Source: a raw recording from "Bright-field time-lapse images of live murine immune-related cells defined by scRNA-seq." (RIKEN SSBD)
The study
The depositors filmed single live mouse cells in bright field, then isolated each with an automated cell picker and profiled it by single-cell RNA sequencing, which gave its type. One set covers three cell lines (T cell, leukemia, hematopoietic progenitor); the other covers primary peripheral blood mononuclear cells (CD4+ T, CD8+ T and B cells).

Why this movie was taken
It is one of many in the primary blood set, a collection pairing live images with sequencing-defined cell types; it was not chosen for any event. The cell was typed as a CD8+ T cell. Imaging is greyscale transmitted light (Nikon Ti2-E, 20x objective), one focal plane, without a fluorescent reporter; brightness is optical contrast and depends on focus. There are 30 frames, 1 min apart, from 0 to 29 min. The field is a 32 x 32 µm crop, enlarged from 100 to 400 pixels (0.08 µm per pixel as shown; original sampling 0.32 µm), with fixed contrast and no frames dropped or averaged. The crop appears re-centred on the cell in each frame (inferred), so travel cannot be read from position. No treatment or control is recorded; medium, temperature and substrate are unknown.

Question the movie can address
What do the outline, size and optical texture of this cell do over 29 min, if anything?

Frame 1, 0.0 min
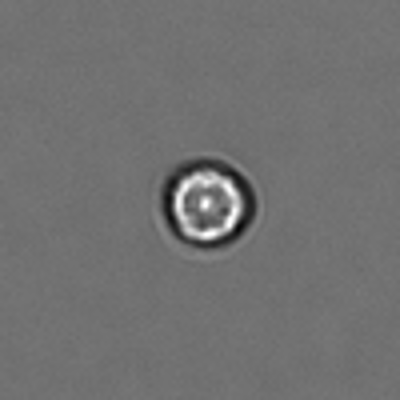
A circulating CD8+ T cell is a small cytotoxic lymphocyte whose compact nucleus fills most of its volume, leaving only a thin shell of cytoplasm for its mitochondria and few granules. Beneath the membrane, cortical actin, coupled to it by ERM proteins, holds the resting cell round and carries short microvilli, which are too fine to see here. In other work, chemokine or integrin signals break this symmetry within minutes: Rac-driven actin pushes out a leading edge, while myosin II contracts the rear into a uropod. Antigen recognition instead spreads the cell against its target. No stimulus is recorded here, so the movie asks what an isolated blood cell does on its own over half an hour: whether it stays round, ruffles, polarises, swells or dies.

At the start the cell is about 7 to 7.5 µm across, the size of a small, unblasted lymphocyte. It is rounded and unpolarised, with no lamellipod, uropod or blebs, though one flank bulges slightly, perhaps from local cortical activity. Its sharp refractile border suggests an intact membrane around dense contents. The mottled interior could reflect chromatin and organelles, but the bright central spot may simply be light focused by a spherical cell, so I would not call it a nucleolus.

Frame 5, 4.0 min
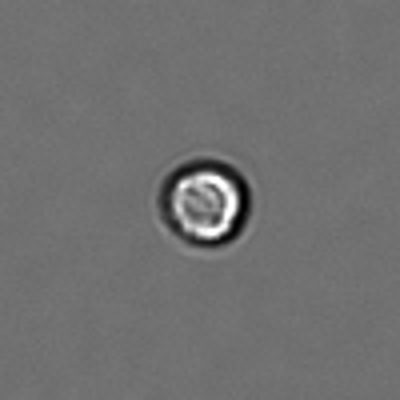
The CD8+ T cell is mechanically active but has not committed to a direction. Within a minute it stretches and pushes out a small, irregular protrusion of roughly 1 µm from the flank that already bulged. By 2 min that projection has largely gone, leaving the body oval, and by 4 min the cell is again round and about 7 µm across. This is probably a local burst of actin assembly, or a brief weakening of the cortex that let cytoplasm push outward, followed by actomyosin tension pulling the surface back. Without a sustained cue or firm adhesion, such a protrusion would not be expected to stabilise into a leading edge. A tumbling, slightly lopsided cell could account for some of the shape change, though less easily for the ragged projection.

The refractile border persists and the cell ends no larger, so nothing suggests lysis or lasting swelling. The central spot disappears as the shape changes, which supports its being a lens effect.

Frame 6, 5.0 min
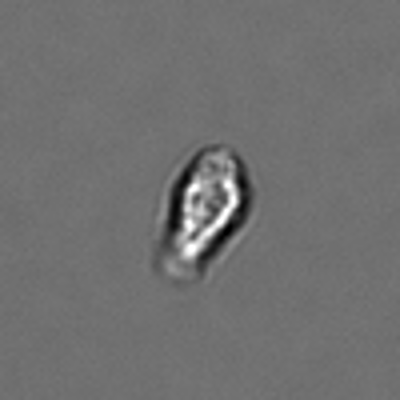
The CD8+ T cell abruptly breaks its round symmetry. Within one minute it lengthens from about 7 to nearly 12 µm and narrows to roughly 6 µm, tapering toward one end into a faint, low-contrast extension. Lengthening while narrowing suggests redistribution of a similar volume rather than swelling. Rotation of a rigid, already elongated cell fits less well, because the end-on outline should have been no wider than the present waist.

Probably, actin assembly is pushing out one end while myosin II squeezes the cortex elsewhere, driving cytoplasm along the axis and perhaps deforming the nucleus. The faint end points the way the cell is travelling across the field, about 8 µm in this minute, which favours a thin lamellipod over a trailing uropod. The cell also moved 4 to 7 µm per minute while rounded, however, so it may be carried passively, and front and rear stay provisional. Its smooth outline and the still-refractile body argue against apoptotic blebbing or lysis. The round shape at 4 min now looks like a pause between bursts of activity rather than a return to rest, but a single frame does not establish stable polarity or migration.

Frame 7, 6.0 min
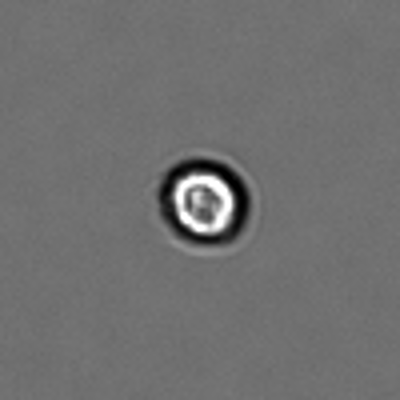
The CD8+ T cell gives up its elongated shape within a minute, so the polarity seen at 5 min was transient. Its length falls from nearly 12 to about 7 µm, the tapered end and faint extension disappear, and the body widens slightly into a nearly circular outline. Broadening as it shortens suggests that cytoplasm flowed back into the body, with no detached fragment visible. Probably, actin assembly at the protruding end stopped and cortical actomyosin tension, perhaps helped by weak adhesion letting go, pulled the cell round.

An elongated cell tipping on end could look similar, but this outline is wider than the earlier waist; the margin is small and focus-dependent, so tipping is not excluded. The stronger, continuous refractile rim fits a rounder, thicker cell, although focus may contribute. This speed and reversibility favour an intact, mechanically active cell over one that is dying, and roundness looks like the state it returns to between excursions.

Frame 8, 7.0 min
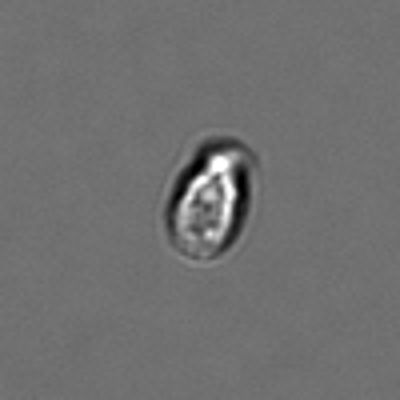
The CD8+ T cell polarises again within a minute of rounding up, this time with two visibly different ends. It lengthens from about 7 to 10 µm and narrows to just over 6 µm, again more consistent with redistributing its contents than with swelling. One end tapers to a highly refractile knob with a faint, curved lip beside it. The opposite end is broad, with a weaker border and mottled contents, as expected if it has thinned or flattened.

One reading is a myosin-contracted, uropod-like knob behind an actin-driven broad front, but the lip could instead be a small lamellipod. The cell shifts about 7 µm across the field in this minute, more toward the broad end than the knob, which mildly favours the first reading. It moves about as fast when rounded, so passive carriage could give the same picture, and tilt could exaggerate the difference between the ends. The compact body and continuous outline give no sign of lysis.

Repeated elongation suggests an unstable polarity program, intrinsic or triggered by unrecorded cues, so my view of roundness as the cell's resting state was premature.

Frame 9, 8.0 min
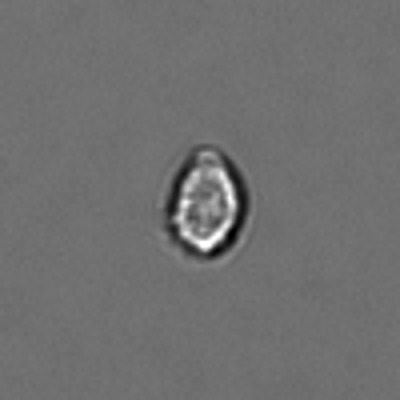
The CD8+ T cell stays elongated for a second minute but reorganises its two ends, so the axis outlasts the structures on it. The refractile knob and curved lip are gone, and a small, low-contrast cap about 2 µm wide sits at that end. The opposite end, broad and weakly bordered a minute ago, has drawn into a blunt, strongly refractile point. The cell shortens from about 10 to 9 µm at nearly unchanged width, so it has probably thickened out of the plane or tilted rather than lost volume.

Probably, actomyosin contraction gathered the broad end while tension relaxed at the knob, leaving a thin protrusion or small bleb there. That could be a polarity reversal, but a cell that turned end over end within the minute could look much the same. Either way, the knob now looks less like a stable uropod.

A tiny spike on one flank hints at local membrane activity. The continuous body border still argues against lysis.

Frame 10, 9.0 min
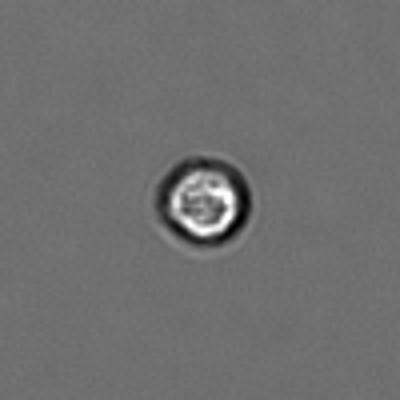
The CD8+ T cell rounds up again, ending an elongated bout that spanned two frames rather than one. It shortens from about 9 to just over 7 µm while widening from about 6.5 to nearly 7.5 µm. The low-contrast cap and flank spike disappear, and the refractile point blunts into the contour. If the cell is roughly symmetrical about its long axis, these dimensions imply nearly the same volume, so its contents have probably been redistributed, without swelling or loss.

Cortical actomyosin tension probably drew the ends in once actin-driven protrusion failed to hold. Tipping on end fits less well because the outline is wider than the former waist, although the broader border suggests a focus change that could add to that width.

This repeated return partly restores roundness as a recurring low-asymmetry state, which I discounted too quickly at 7 min, but one-minute sampling cannot establish a rhythm. The uneven interior may reflect shifted organelles or altered focusing; the intact border gives no sign of lysis.

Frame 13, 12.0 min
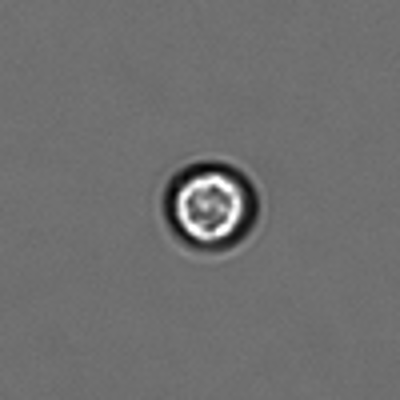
The CD8+ T cell stops changing shape on a large scale and stays rounded through four consecutive frames, its longest quiet spell so far. Blunt corners and a flattened flank remain at 9 and 10 min, then smooth out by 11 to 12 min, leaving a nearly circular outline about 7.5 µm across. Probably, protrusive actin assembly has subsided and cortical tension has become more even, erasing the last local bulges. Tipping on end is now harder to argue, since an elongated cell would have to stay upright for minutes and still look wider than its former waist.

The slight difference in diameter is within focus uncertainty, and the even refractile border gives no sign of swelling, blebbing or lysis. The mottled interior rearranges every minute, so the cell may be rotating or moving its organelles, although focus contributes. A strong central spot has not returned with roundness, so my lens explanation must depend on focus as well as shape.

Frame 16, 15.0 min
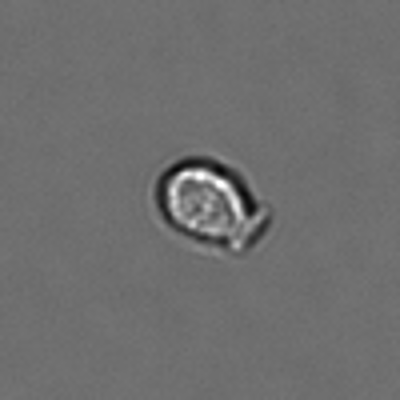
The CD8+ T cell ends its quiet spell, first rearranging within a nearly round outline and then polarising. At 13 min a refractile cleft makes the interior look two-lobed, although the outer border shows no matching furrow. By 14 min the cleft is gone, which argues against division. It may have been a brief cortical fold or nuclear indentation, with focus contributing. A shallow, low-contrast bulge then appears on one flank, and by 15 min the cell is a teardrop nearly 10 µm long and 6.5 µm wide, its narrow end flaring into a thin lip almost 4 µm across.

The lip is probably an actin-driven lamellipod or ruffle seen partly edge-on, while myosin II narrows the body behind it. It does not clearly grow from the earlier bulge, so the protrusion site either moved or the cell turned. A similar lip at 7 min now fits a small lamellipod better than a uropod at that end, though front and rear remain unproven. The body border stays intact, without signs of lysis.

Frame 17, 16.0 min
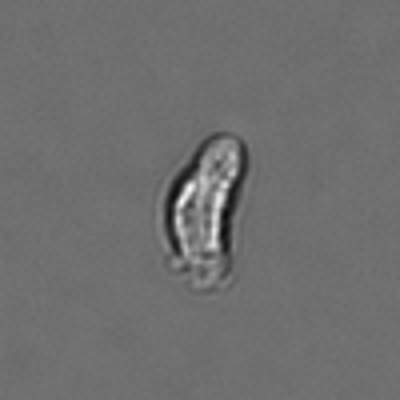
The CD8+ T cell takes its polarisation further, into its most elongated form so far. Within a minute it lengthens from nearly 10 to about 12.5 µm, while the main body narrows from 6.5 to roughly 5.5 µm. A shallow waist sets off a smooth, rounded lobe about 4 µm wide, and the other end breaks into small, low-contrast folds or lobes. Probably, actomyosin squeezes the flanks and drives cytoplasm along the axis, with the nucleus deforming with it, though its outline cannot be identified.

The ragged end faces the direction in which the cell travels, between 9 and 10 µm across the field in this minute. That favours it being the earlier lip, now ruffling as a front, with the smooth lobe as the trailing part. The reverse arrangement is not excluded, because the cell also moved about 6 µm per minute while rounded and may be partly carried along. Small blebs are also possible, but the refractile flanks remain sharp and nothing has clearly detached, so lysis or division is not indicated.

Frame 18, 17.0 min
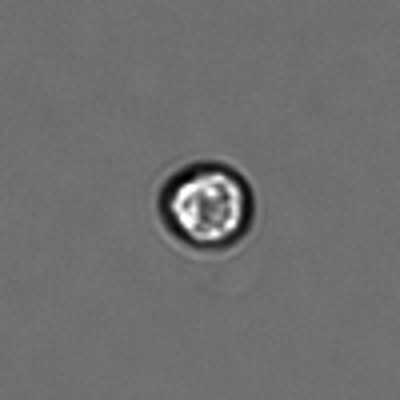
The CD8+ T cell collapses its most extreme elongation within a minute, showing that even this strong polarity was not held. The body shortens from about 12.5 to 7.5 µm and widens from about 5.5 to 7.5 µm, so a rigid cell merely tipping on end cannot explain the change. Probably, protrusive support failed and cortical tension drew the cytoplasm, and a pliable nucleus, back into a compact body. The waist and ragged folds are gone, and the strong, continuous refractile border argues against lysis.

The rounding may be incomplete: a very faint, smooth arc reaches about 3 µm beyond the body, on the side where the ragged end had been. It could be a thin lamellipod outlasting the retraction, which would fit the ragged end having been ruffling membrane. A dilute, fluid-filled bleb or an out-of-focus membrane fold is also possible, and its connection to the body is not resolved.

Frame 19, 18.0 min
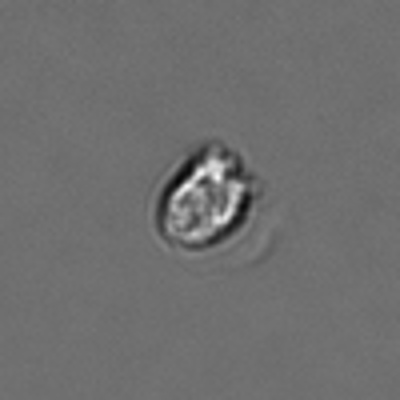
The CD8+ T cell leaves its compact form after only a minute, but this polarisation is irregular. The body lengthens from about 7.5 to 9.5 µm and narrows to roughly 6.5 µm, consistent with shifting its contents rather than swelling. One end stays smooth and rounded, while the other becomes notched and carries small projections of about 1 µm. Probably, uneven actin assembly and cortical contraction are folding or ruffling the membrane there; small blebs are also possible.

The faint arc persists, now spread along a flank and reaching about 2 µm beyond the body. Its persistence and changed shape favour a thin, cell-associated sheet, such as a lamellipod, over a chance focus artefact, though a dilute bleb remains possible. It lies away from the ragged end, so the two may be separate membrane domains rather than one structure, weakening the link I drew at 17 min unless the cell turned. The refractile flanks argue against lysis, but front and rear remain unproven.

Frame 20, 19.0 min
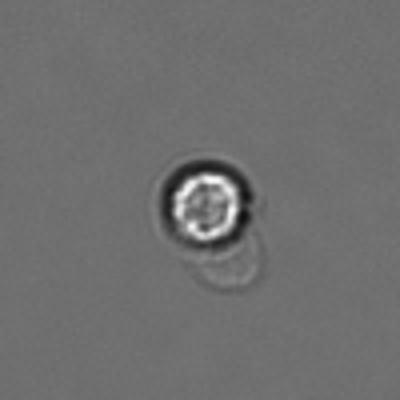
The CD8+ T cell rounds up its body while keeping, and better defining, a separate pale domain of its surface. The body shortens from about 9.5 to 7.5 µm and widens from 6.5 to 7.5 µm, and the ragged end smooths away except for a small nick on one flank. Cortical tension has probably drawn the folded membrane back in, without clear swelling or volume loss.

The broad, faint arc is now a smooth dome about 5 µm wide, reaching about 3 µm beyond the body. Its low contrast and lack of visible granules mean it is thin or dilute. It could be an adherent lamellipod spared by the retraction, or a bleb, where membrane has separated from the cortex and filled with fluid. The rounded contour makes a bleb more plausible than I allowed at 18 min, although at least two minutes' persistence is long for a typical retracting bleb. A persistent blister could signal injury, but the dense, refractile body argues against lysis so far.

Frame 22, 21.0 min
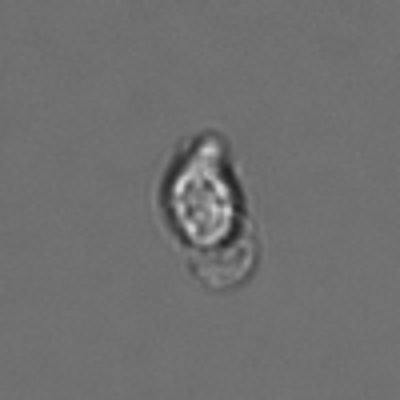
The CD8+ T cell organises its body along an axis with the pale domain at one end, its clearest hint of polarity so far. By 20 min the domain broadens from about 5 to 7 µm and extends about 4 µm, while the body flattens slightly against it. By 21 min the domain narrows to under 6 µm, and the body lengthens to about 9.5 µm, tapering opposite it into a refractile knob. Its estimated volume is nearly unchanged.

The domain's changing width, new internal texture and uneven edge favour a thin, ruffling lamellipod over a fluid-filled bleb, weakening my emphasis on a bleb at 19 min. Probably, branched actin spreads this sheet while myosin II gathers the opposite end into a uropod-like knob. The domain leads and the knob trails as the cell travels about 10 to 12 µm per minute across the field, as expected of a front and rear. The rounded cell also moved at about 6 µm per minute, so some of this travel may be passive and the assignment stays provisional. A separate, pale cell ghost would have to be touching and moving with the T cell, which fits less well. The refractile body still argues against lysis.

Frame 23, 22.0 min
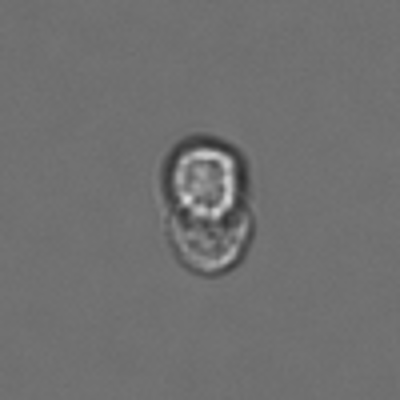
The CD8+ T cell shifts from a tapered form to a compact body joined to a larger, better-defined pale domain. The opposite knob disappears within a minute and the body shortens from about 9.5 to just under 7 µm at nearly constant width. Meanwhile the domain widens from under 6 to about 7 µm and reaches nearly 5 µm beyond the body. The body now looks smaller than in its earlier round states, so cytoplasm has probably moved into the domain, driven by contraction at the knob end, though focus limits volume estimates.

The domain's stronger, continuous border and mottled contents suggest it has thickened and may hold organelles, so "thin sheet" at 21 min now fits less well. It could be a broad, actin-supported front or a cytoplasm-filled bleb whose cortex has re-formed. A persistent injury blister or a second, touching cell also remains possible. The knob's loss argues against a stable uropod, and the refractile body gives no clear sign of lysis.

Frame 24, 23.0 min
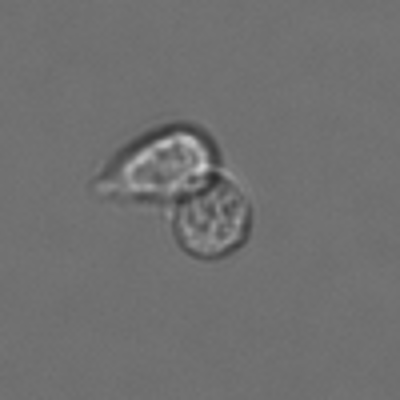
The CD8+ T cell now lies against, or has divided its contents between, two unlike bodies. The pale domain resolves into a nearly complete, rounded body about 6.5 by 7.5 µm, with its own border and granular contents, partly overlapped by the refractile one. This frame alone would suggest a neighbour. However, no other cell was visible in the surrounding field when the domain first appeared as a faint arc at the T cell's edge, and it has since kept pace over about 60 µm of travel. A fixed cell being uncovered would have been left behind. Cytoplasm, perhaps with the nucleus, pushed into a broad front or a large, cortex-lined bleb fits at least as well. A neighbour carried along with the T cell is not excluded. The combined outline covers about 1.5 times the round cell's area, which flattening could provide without added volume. Division fits poorly with two such unlike bodies.

The pale body's low contrast need not mean dilute contents or death, because intact lymphocytes filmed the same way can also look mottled and weakly bordered. The refractile body lengthens from just under 7 to about 9 µm, narrows, and tapers to a thin tip away from the contact. The tip trails the direction of travel, so it is more likely a uropod or retraction tail than a leading protrusion. Overlap alone does not show recognition or killing.

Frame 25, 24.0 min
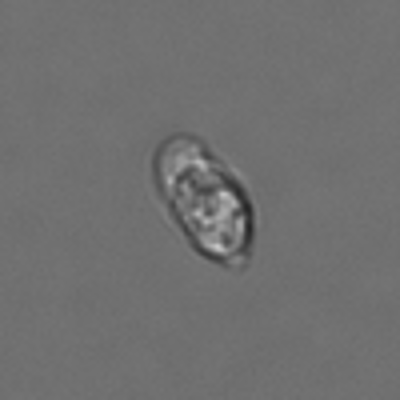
The CD8+ T cell and its pale domain overlap far more within a minute, forming one spindle about 12 µm long and 6 µm wide. A mottled, refractile part nearly 9 µm long carries a smooth, pale lobe about 4.5 µm wide at one end, and an internal edge crosses the junction.

The mottled part now lies on the side where the granular, pale body lay a minute ago, and the smooth lobe on the side where the refractile body lay. If this is one cell, its contents have probably continued into the former domain, while the old body, at the trailing end, has emptied and shrunk. If there are two cells, the T cell has crawled across its neighbour or the pair has rotated; the confused internal texture would fit two stacked cells. One-minute sampling cannot decide, and which body is the T cell is not secure.

A 1 µm pale tip at the far end points the way the whole structure is travelling, so it is more likely a small protrusion or membrane fold than a uropod. Nothing shows stable conjugation, killing or lysis.

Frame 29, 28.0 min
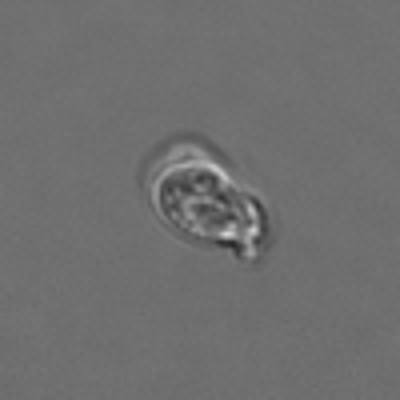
The CD8+ T cell settles from two overlapping regions into a mottled body with a pale hood, but its front and rear remain unclear. At 25 min, within an outline about 8.5 by 9.5 µm, a pale, ring-like region overlaps a mottled crescent, so two cells, or one cell folded or still shifting its contents between lobes, remain possible. By 26 min a pale veil wraps one end and part of a flank, and it stays at that end as a 2 to 3 µm hood through 28 min. Opposite it, small folds appear at 27 min and become a refractile, knobby projection by 28 min.

The shape resembles a crawling T cell with a thin front and a uropod, but the cell is travelling across the field toward the folded side, with the hood trailing. Either the folds are ruffling membrane at the front and the hood is a trailing remnant, or the cell is carried passively and travel does not reveal its polarity. The folds shift around the body between 27 and 28 min, so the axis is still loose.

Similar hoods come and go beside lone CD8+ T cells filmed the same way, so this one need not be a neighbour, though a hidden one remains possible. The dense, textured body gives no sign of lysis, but active migration remains unproven.

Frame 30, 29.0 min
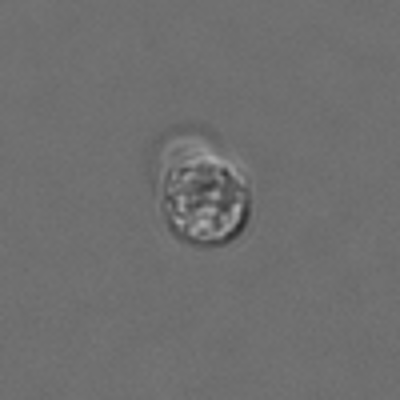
The CD8+ T cell draws in its folded end while the pale hood persists. Within a minute the knobby projection disappears and the body shortens from roughly 10 to 7 µm, widening from about 6 to nearly 7 µm. The hood, about 4 µm wide, remains at the same end, reaching nearly 2 µm beyond the body. Probably, cortical tension has pulled the folded membrane back in, while the hood is held by actin or adhesion. Faint lines within it could be ruffles or optical fringes, and a dilute bleb or a mostly hidden neighbour remains possible.

The hood still trails as the cell moves about 8 µm across the field, so I would not call it a front, and the polarised shape of 28 min was not stable. Over 29 min the cell travels more than 200 µm along a nearly straight path, even while rounded, so passive carriage is likely to contribute and active migration is unproven. Meanwhile it repeatedly elongates and recompacts, ending near its starting diameter with a continuous border and dense, textured contents. That favours a viable cell with an active cortex over one swelling or lysing, but the trigger and any cell contact remain unproven.

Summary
A small CD8+ T cell balances actin-driven protrusion against actomyosin tension in its cortex, while a pliable nucleus limits how far it can deform. These mechanisms come from other work; this movie shows only shape and optical contrast. The cell starts round, about 7 to 7.5 µm across, briefly protrudes by about 1 µm, then elongates at 5 min and again at 7 to 8 min, rounding up between. It stays rounded from 9 to 12 min, polarises at 15 min, and reaches about 12.5 by 5.5 µm at 16 min before recompacting within a minute.

From 17 min a pale domain emerges as a faint arc at the cell's edge, growing by 22 to 23 min into an almost complete second outline. No neighbour is seen approaching, and the domain keeps pace with the travelling cell, which favours a broad protrusion or large bleb receiving the cell's contents; a neighbour carried along with it is not excluded. From 24 min the mottled part lies on the domain's former side. A pale hood remains opposite small folds, which form a knobby projection by 28 min and are gone at 29 min. No division or clear lysis is visible.

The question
The movie answers this partly. The outline clearly changes: the cell alternates between rounded (0, 4, 6, 9 to 12 and 17 min) and elongated (5, 7 to 8 and 15 to 16 min) forms, often within a minute. Early changes pair lengthening with narrowing, so roughly constant volume is plausible, and the body ends near its starting diameter. One focal plane cannot measure volume, and the pale domain from 17 min makes the cell's true extent uncertain.

Texture changes too: the central spot at 0 min is lost, and the strong refractile rim weakens, mostly between 18 and 24 min, leaving coarser mottling. Intact lymphocytes in the same collection can look like this throughout, so it need not mean damage. A change in the cell's height, flattening, organelle movement and focus cannot be separated.

Although the crop follows the cell, the fixed background pattern reveals its travel: about 224 µm net, nearly straight, at about 8 µm per minute. It moves about 6 µm per minute even while rounded, and three other CD8+ T cells in the collection shift in roughly the same direction, so passive carriage or drift probably contributes. Active migration and the cause of the shape changes remain unanswered.

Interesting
1. The cell repeatedly polarises and recompacts without a recorded stimulus. This could be excitable actin and myosin activity, or a response to medium, substrate or handling; in other work, serum polarises a minority of naive human T cells, often for only a few minutes (PMC10562802). I am confident of the shape cycles, not their cause. Faster 3D imaging with an F-actin reporter, on adhesive and non-adhesive surfaces with Arp2/3 or myosin II inhibition, would test this.

2. The pale domain leads the cell's travel at 17 to 22 min, while the hood trails it at 26 to 29 min. The cell may have moved its contents forward into the domain and left its old body as the hood. A lone CD4+ T cell in the collection makes a smaller pale lobe, becomes dumbbell-shaped and rounds up. My confidence is low to moderate, because two cells moving together could look similar. Uncropped frames, a membrane dye and a nuclear dye would distinguish them; doublet checks on the sequencing would show whether two cells were picked.

3. The weaker rim and coarse texture late in the movie could mean spreading, settling to a different height, or defocus; loss of cell contents is less likely but not excluded. I am confident the contrast changed, but not why. Quantitative phase imaging through focus, with an adhesion-contact readout and viability dye, would help.

